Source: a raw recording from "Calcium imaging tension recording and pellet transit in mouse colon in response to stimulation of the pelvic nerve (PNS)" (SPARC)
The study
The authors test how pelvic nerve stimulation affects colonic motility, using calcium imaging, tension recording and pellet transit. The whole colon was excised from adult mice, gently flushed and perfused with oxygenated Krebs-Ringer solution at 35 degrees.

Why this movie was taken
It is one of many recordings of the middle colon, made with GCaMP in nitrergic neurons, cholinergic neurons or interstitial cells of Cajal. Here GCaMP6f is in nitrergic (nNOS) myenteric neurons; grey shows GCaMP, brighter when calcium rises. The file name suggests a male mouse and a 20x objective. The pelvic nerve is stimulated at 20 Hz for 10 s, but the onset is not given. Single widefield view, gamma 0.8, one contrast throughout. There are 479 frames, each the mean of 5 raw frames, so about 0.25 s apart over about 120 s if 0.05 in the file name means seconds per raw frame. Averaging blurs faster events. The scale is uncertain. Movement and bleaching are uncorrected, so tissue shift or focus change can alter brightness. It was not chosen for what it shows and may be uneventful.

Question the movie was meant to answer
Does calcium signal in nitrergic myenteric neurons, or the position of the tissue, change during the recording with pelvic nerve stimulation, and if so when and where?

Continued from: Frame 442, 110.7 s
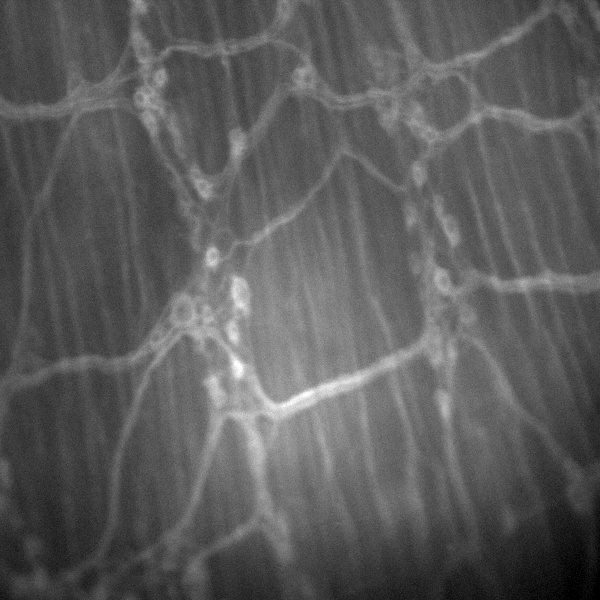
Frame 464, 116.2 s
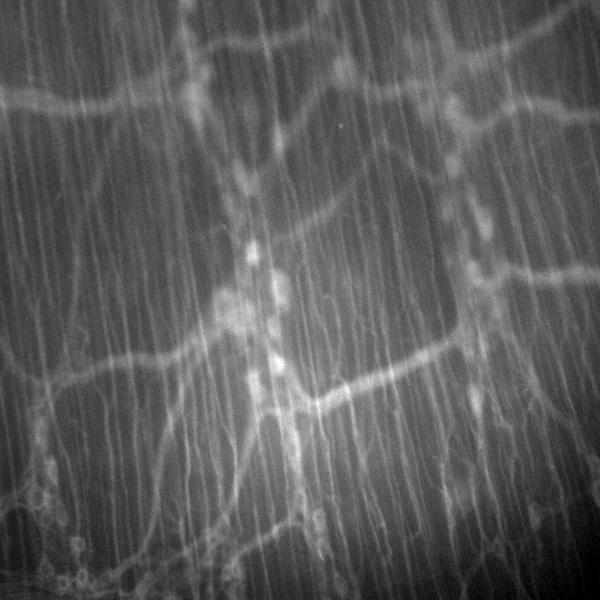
The colon wall reverses once more, probably as muscle elsewhere contracts or relaxes. The plexus slips back by about a tenth of the bright strand's length, pauses around 111.7–113.5 s, then travels steadily the other way by roughly a third of that length. Ganglia on the trailing side move further than those ahead, closing spacing along the gut by about 4%, while circumferential spacing barely changes. Slight further longitudinal shortening or tilt would fit.

The wall also crosses the focal plane: somata, individual strand axons and fine fibres are crisp together at 111.7–112.5 s, then ganglia blur while branching parallel fibres become sharpest. This again suits axons running in the circular muscle. Lower-left somata are sharp at the end, when central ones are not, as in a tilted or curved wall.

The small nitrergic soma near the strand's origin shows a rim and dark nucleus by 111.7 s, so its filled look at 110.7 s was largely defocus. It looks filled again only as blur returns, leaving no convincing calcium rise.

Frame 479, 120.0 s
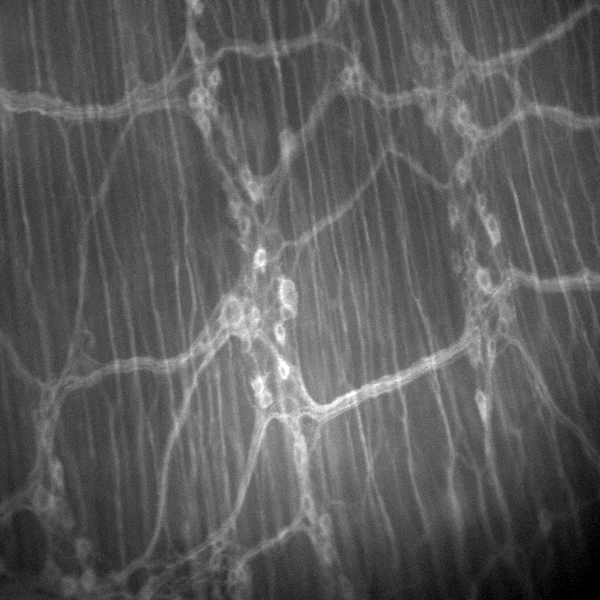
The colon wall is still moving as the recording ends, with one small out-and-back movement, probably as muscle elsewhere shortens and relaxes. The plexus travels about a tenth of the bright strand's length toward the strand's far end, fastest before 117.5 s. It turns near 118 s, then gives back more than half of that by 120.0 s. Ganglionic spacing changes by no more than about 2%, so this patch is carried without clear local contraction.

The wall also passes through the focal plane: central somata and individual strand axons become crisp as many fine fibres soften, while the lower-left somata blur, as in a tilted wall. The small nitrergic soma near the strand's origin regains its rim and dark nucleus, again marking its filled look as defocus.

Overall, the movie shows small shuttling movements throughout and one much larger sequence from about 36 to 76 s, with local circular shortening inside it. A subset of nitrergic neurons raised calcium from 42–50 s to about 67–71 s and then returned to their earlier brightness. The sequence fits a pelvic-evoked contraction if the nerve was stimulated at 30–40 s, as in the published protocol (PMC11937701), but no stimulus mark in this recording confirms that.

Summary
Nitrergic myenteric neurons include inhibitory motor neurons. Their nitric oxide relaxes colonic muscle, while cholinergic neurons excite it, and pelvic input can recruit both. Here nitrergic somata sit in ganglia linked by axon strands, and probable motor axons run along the circular muscle.

The wall moved throughout. For the first 36 s it mostly shuttled by up to about half the bright strand's length, with a jump at 17.1–17.8 s. A larger sequence followed. The plexus lurched one way at 36.2–37.7 s, then from 57 to 61 s swept far the other way, jumping at 57.7–58.5 s. It stayed displaced and returned at 70–76.8 s. Spacing around the circumference fell by about 15% at 46–50 s, largely re-expanded, fell again by about 10% at 59–64 s, then recovered. Ganglia became up to 13% further apart along the gut by 68–77 s and returned to starting spacing by 92 s. Small movements then resumed.

At least six nitrergic neurons in separate ganglia raised calcium, the first from about 42–43 s and the others at 46–50 s. Those that could be followed fell by about 67–71 s, and the far-end pair was back near baseline by about 76 s. Neighbouring somata stayed level or dimmed slightly.

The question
Largely answered for what and when. Tissue position changes repeatedly across the whole field, most strongly at 36–76 s. Calcium rises in a selected subset: the large somata of the central ganglion, one below the strand's origin, two at its far end and one isolated soma. Brightness against their surroundings rose by roughly 15–45%. In the same place and focus at about 19 and 54 s, those still in view differ clearly, so uneven light, blur or fixed expression is a poor explanation.

The link to the nerve is probable, not proven. This file gives no onset, but the same stimulus was delivered 30 s into two-minute videos in a published study of this preparation (PMC11937701). In four of five sister recordings checked, the largest excursion also begins at about 32–39 s. No recording without stimulation was available, and spontaneous contractions look similar.

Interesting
1. The active neurons turned on with local circular shortening, not clearly in the first seconds of a stimulus at 30 s. This resembles the "on" nitrergic neurons that fire after movement onset in spontaneous and evoked contractions (PMC11937701), so they may be driven by the contraction circuit more than by the pelvic nerve directly. Confidence is high for the rise and moderate for this reading. A logged stimulus, and hexamethonium to block nicotinic synapses, would test it.

2. Some neighbouring nitrergic somata dimmed slightly around 45–57 s. More than half are reported to fall silent during a contraction (PMC11937701), which would remove inhibition from muscle. Confidence is low, since focus shifts could do this and 0.25 s averages blur roughly 1 Hz activity. Faster motion-corrected imaging with a calcium-insensitive second fluorophore would test it.

3. Circular shortening came in two bouts roughly 13 s apart, with lengthwise stretch outlasting them. Contraction, relaxation and elastic recoil could each contribute, and tilt may exaggerate the size. Confidence is moderate for the shortening and low for a rhythm. Strain mapping with tension recording would test it.

4. Fine fibres and somata repeatedly sharpened at different times, as expected if nitrergic axons supply circular muscle at another level. Confidence is high for the depth difference and moderate for the target. Confocal stacks with smooth-muscle and interstitial-cell staining would show it.

